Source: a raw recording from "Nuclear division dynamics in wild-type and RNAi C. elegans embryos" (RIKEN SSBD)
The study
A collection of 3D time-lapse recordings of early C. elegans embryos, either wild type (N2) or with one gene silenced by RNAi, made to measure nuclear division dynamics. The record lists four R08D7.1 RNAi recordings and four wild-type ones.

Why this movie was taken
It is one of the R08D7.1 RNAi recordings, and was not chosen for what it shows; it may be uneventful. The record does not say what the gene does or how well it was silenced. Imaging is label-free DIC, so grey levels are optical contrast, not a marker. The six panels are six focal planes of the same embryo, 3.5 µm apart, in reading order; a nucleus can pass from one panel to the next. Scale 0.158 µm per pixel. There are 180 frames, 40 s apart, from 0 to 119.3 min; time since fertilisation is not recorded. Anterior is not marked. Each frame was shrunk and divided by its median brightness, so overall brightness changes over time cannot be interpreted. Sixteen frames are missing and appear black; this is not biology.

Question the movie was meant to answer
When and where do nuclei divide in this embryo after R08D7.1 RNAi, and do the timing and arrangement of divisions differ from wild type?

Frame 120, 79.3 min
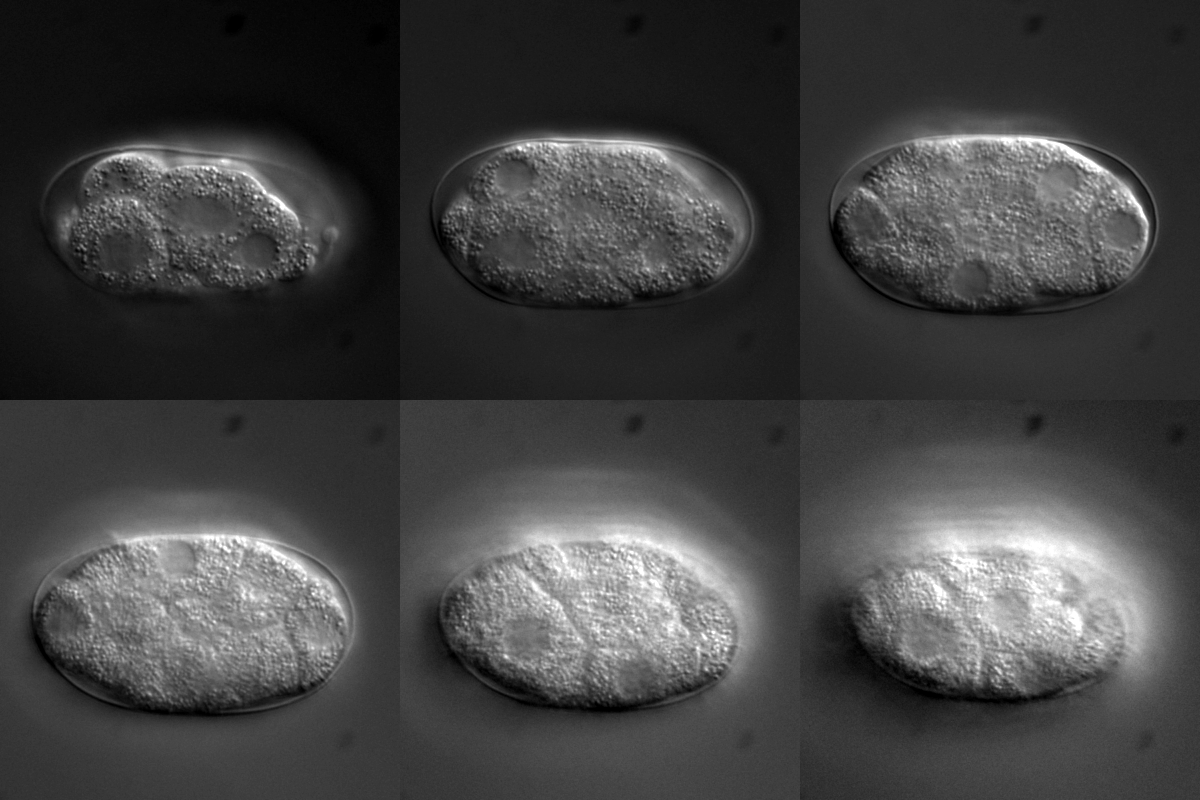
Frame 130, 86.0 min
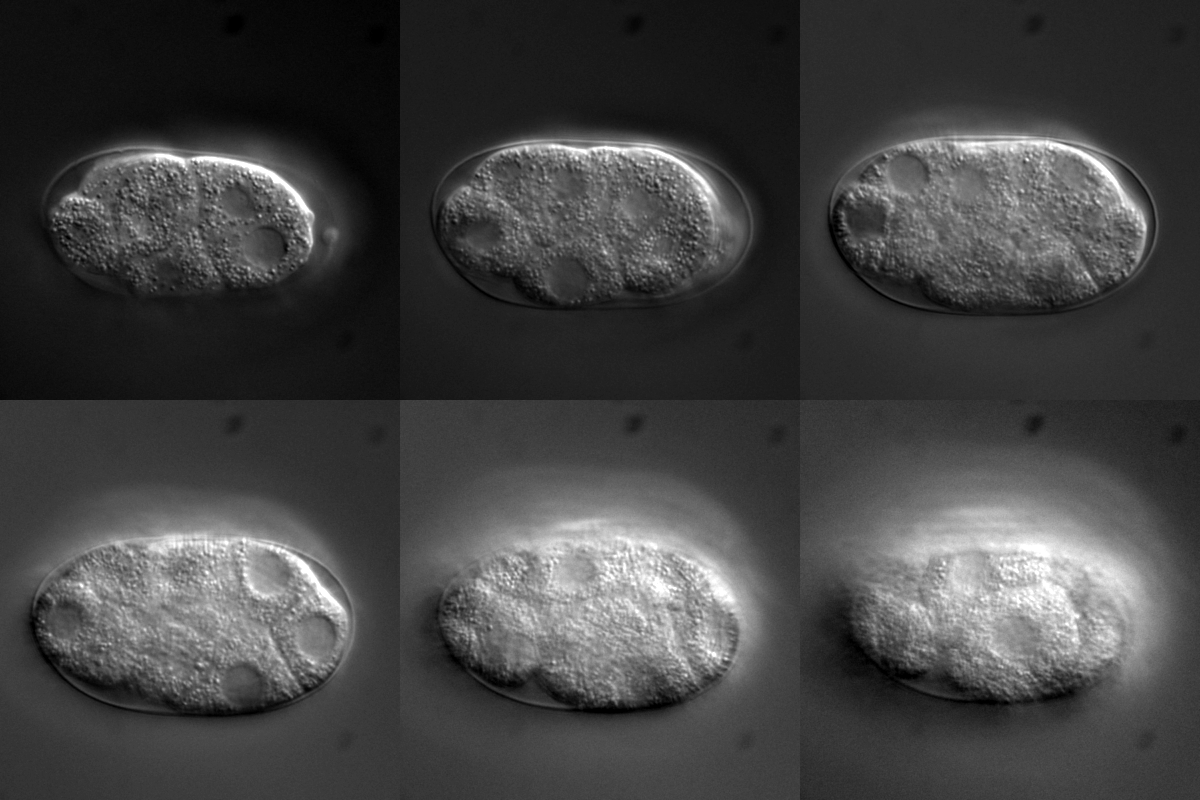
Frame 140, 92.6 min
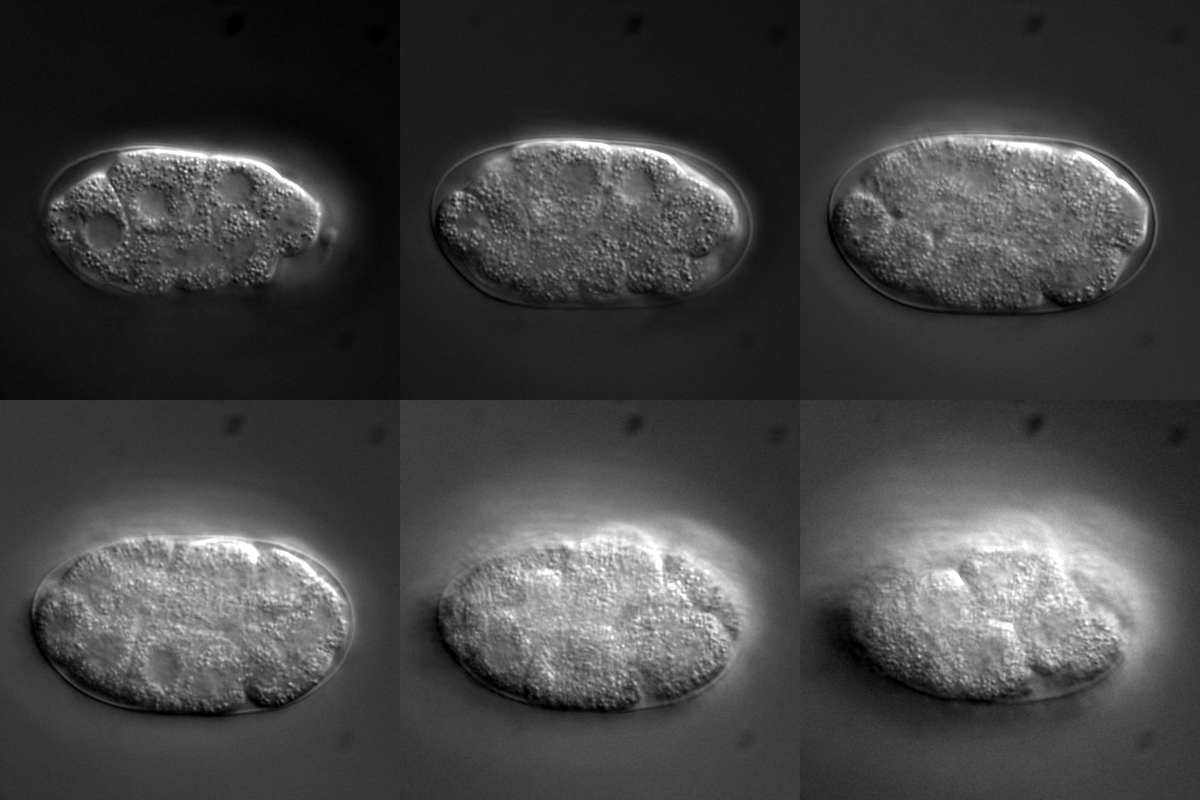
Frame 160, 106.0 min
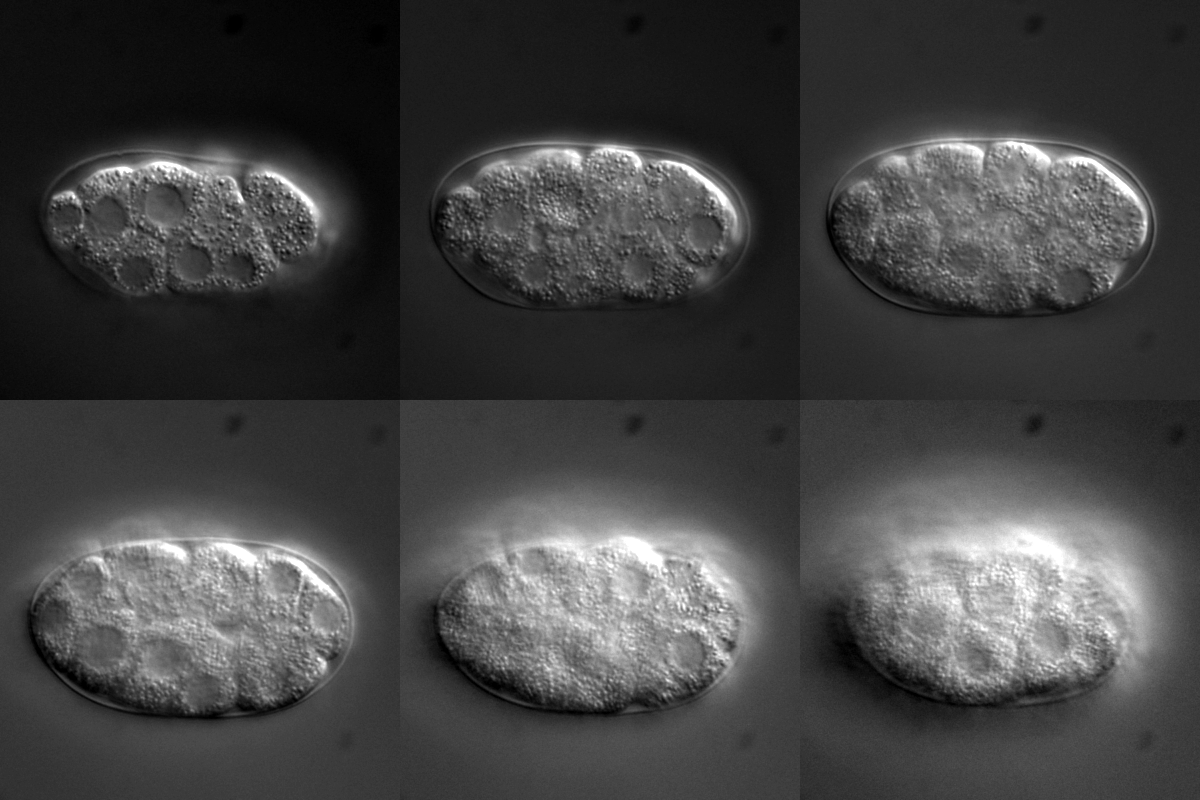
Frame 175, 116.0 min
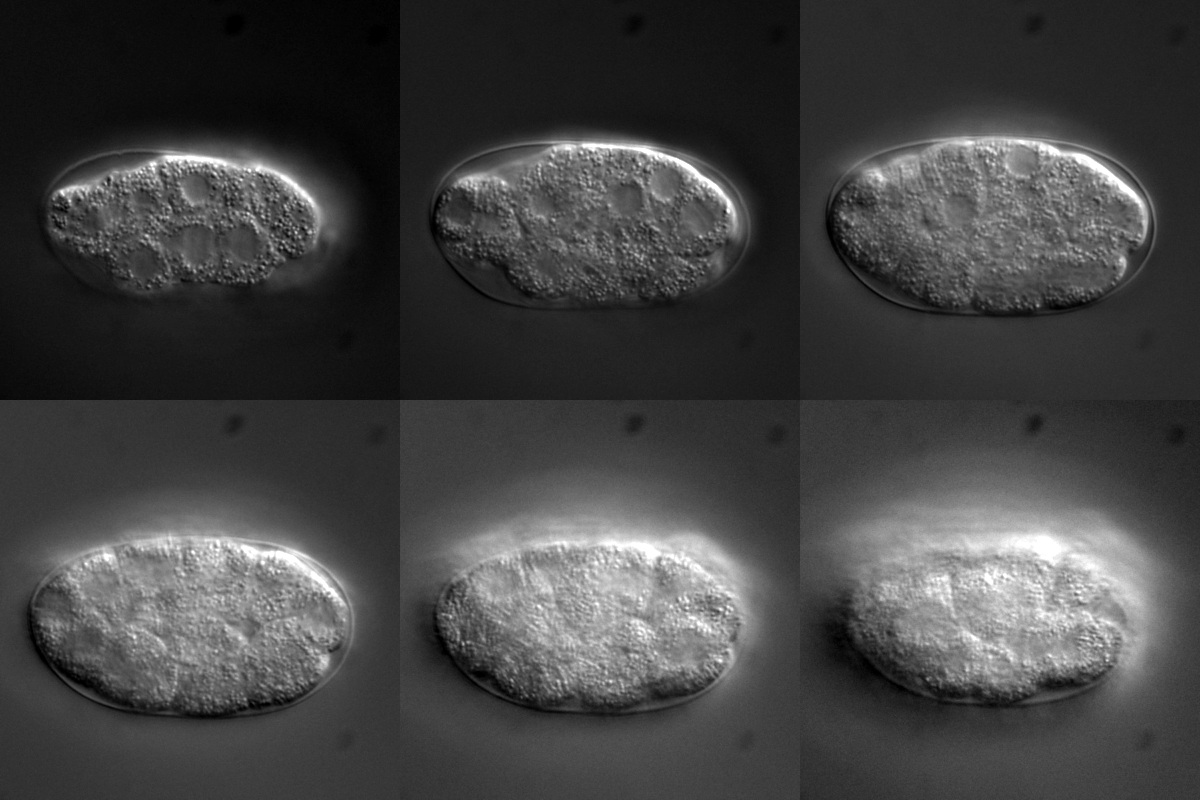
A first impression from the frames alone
The presumed E daughters divide before the sixteen-AB round, probably reversing the expected order. In the frames, two shallow posterior nuclei become stretched clear zones at about 110-111 min. Most AB nuclei are still crisp at 110.6 min and disappear only at about 114-116 min. The published cycle lengths quoted in the notes are about 42 min for E daughters and 28 min for the sixteen AB cells. Applied to this embryo's parent divisions (E about 81 min, AB about 92 min), they would put E daughters slightly after AB. A change of order inside one embryo is harder to blame on temperature or overall pace than an absolute interval. Inference: the gut-specific lengthening of the cell cycle is weakened. The expected gap is only a few minutes, and the cell identities are probable, not certain.

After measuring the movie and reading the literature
Gut precursors divide early, near the surface
In one worm embryo treated with RNAi against R08D7.1, both gut precursor cells were still near the surface and divided a few minutes before the sampled cells of the AB family, whereas in the one wild-type embryo traced they lay inside and divided a few minutes after them.

What is missing comes first. The result rests on one RNAi embryo and one wild-type embryo. No second RNAi embryo was scored: one does not reach the stage, one could not be lineaged after the picture limit, and one was not opened. Cause and mechanism are untested.

In wild-type worms the founder cell of the gut, E, makes two daughters that pause for about 42 min and sink inside before dividing; the MS daughters take 22-24 min and the sixteen AB cells 28 min (PMC4152275).

In this embryo I followed EMS, whose nucleus outlasts both AB divisions, to its division at about 59-61 min into MS and E. E divides at about 81.3 min. After two black frames its two daughters are followed in the shallowest planes. MSa and MSp divide separately at about 104-105 min. Ea enters mitosis at about 109.3 min and Ep at about 110.7. The clear zone of Ea stretches from 1.4 to 5.6 within three frames.

All eight sampled comparison nuclei divide later, mostly at 113-117 min. Only two of the eight were linked to the earlier AB round, and one might belong to C. Ep leads the earliest deep nucleus by only 2-3 min; Ea leads most by 4-6 min. Shape values merge neighbouring nuclei in places, so the pictures carry that part.

In the traced wild type the order is opposite: E at about 53 min, AB sixteen at about 86-88, E daughters at about 91-94 min and already inside; 3 of 3 sampled AB nuclei vanish before both E daughters. The E-daughter cycle is about 40 min there and 29-30 min here, while the sixteen-AB cycle is about 25 and 24 min. Pace therefore does not explain the difference.

Raw-data handling is an unlikely source. The panels are single planes, not projections; median division changes brightness but not shape or timing; the divisions run over consecutive frames. The black frames and 3.5 µm spacing do leave an identity risk.

Early division without ingression is the known pattern of embryos with a weak endoderm programme (PMC4152275), and gastrulation failure follows loss of zygotic transcription (PMC4991786). A wee-1.1 mutant shortens the cycle to 32 min but gastrulates; full conversion to MS fits only partly. The movie ends at 119 min, so late ingression is possible. This is best filed as a new case of a known kind, with its link to R08D7.1 an inference.

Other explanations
1. Wrong identity (C, MS or AB cells). Against: EMS, MS and E divisions followed; MSa/MSp seen dividing separately; C divides in a deep plane at about 84-85 min. For: black frames 124-125 follow the E division, planes are 3.5 µm apart, and six of the eight comparison nuclei were not lineage-traced. About 12%.
2. Full E-to-MS transformation. For: short cycle, no ingression. Against: 29-30 min against 24 for 2MS. Partial change not excluded. About 20%.
3. wee-1.1-like cycle effect only. For: 32 min cycle in the mutant, and its 16AB cycle is also 24 min, as here. Against: those mutants gastrulate, but my control's 16AB cycle is about 25 min too, so the 24 min is not distinctive. About 12%.
4. Embryo-specific sickness, mounting or compression, or failed ingression with secondary early division. One embryo cannot exclude this. About 20%.
5. AB round delayed rather than E early. Against: 16AB interval as in control. About 3%.
6. Imaging artefact. About 2%.

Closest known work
PMC4152275 (opened, passages read) is nearest: it gives wild-type and wee-1.1 cycle lengths and says mutants failing to make intestine tend to divide E daughters early and do not initiate gastrulation. Same: early 2E division with no ingression. Differs: other genes; passages read do not mention R08D7.1 or an E-before-AB order. What is left as new: one R08D7.1 RNAi embryo with this pattern and the order reversal.
PMC4991786 (opened, passages read): ama-1 or sig-7 RNAi gives 92.5% and 86.15% gastrulation-defective embryos. Same: gastrulation failure after RNAi. Differs: scored by P4 and Z2/Z3 position; E timing not in the passages read.
PMC3583717 (not opened): internalisation mechanics, abstract only.

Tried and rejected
Automated nucleus tracking gave about 79 detections per frame, many spurious, so it was not used. Shape following merges adjacent nuclei, so it supports but does not replace the pictures. Tracing RNAi 080514_03 failed at the picture limit. Overall pace was rejected as the explanation. My earlier statement that other RNAi replicates are slow is withdrawn: 080514_02 starts earlier and 080514_03 is not slow.

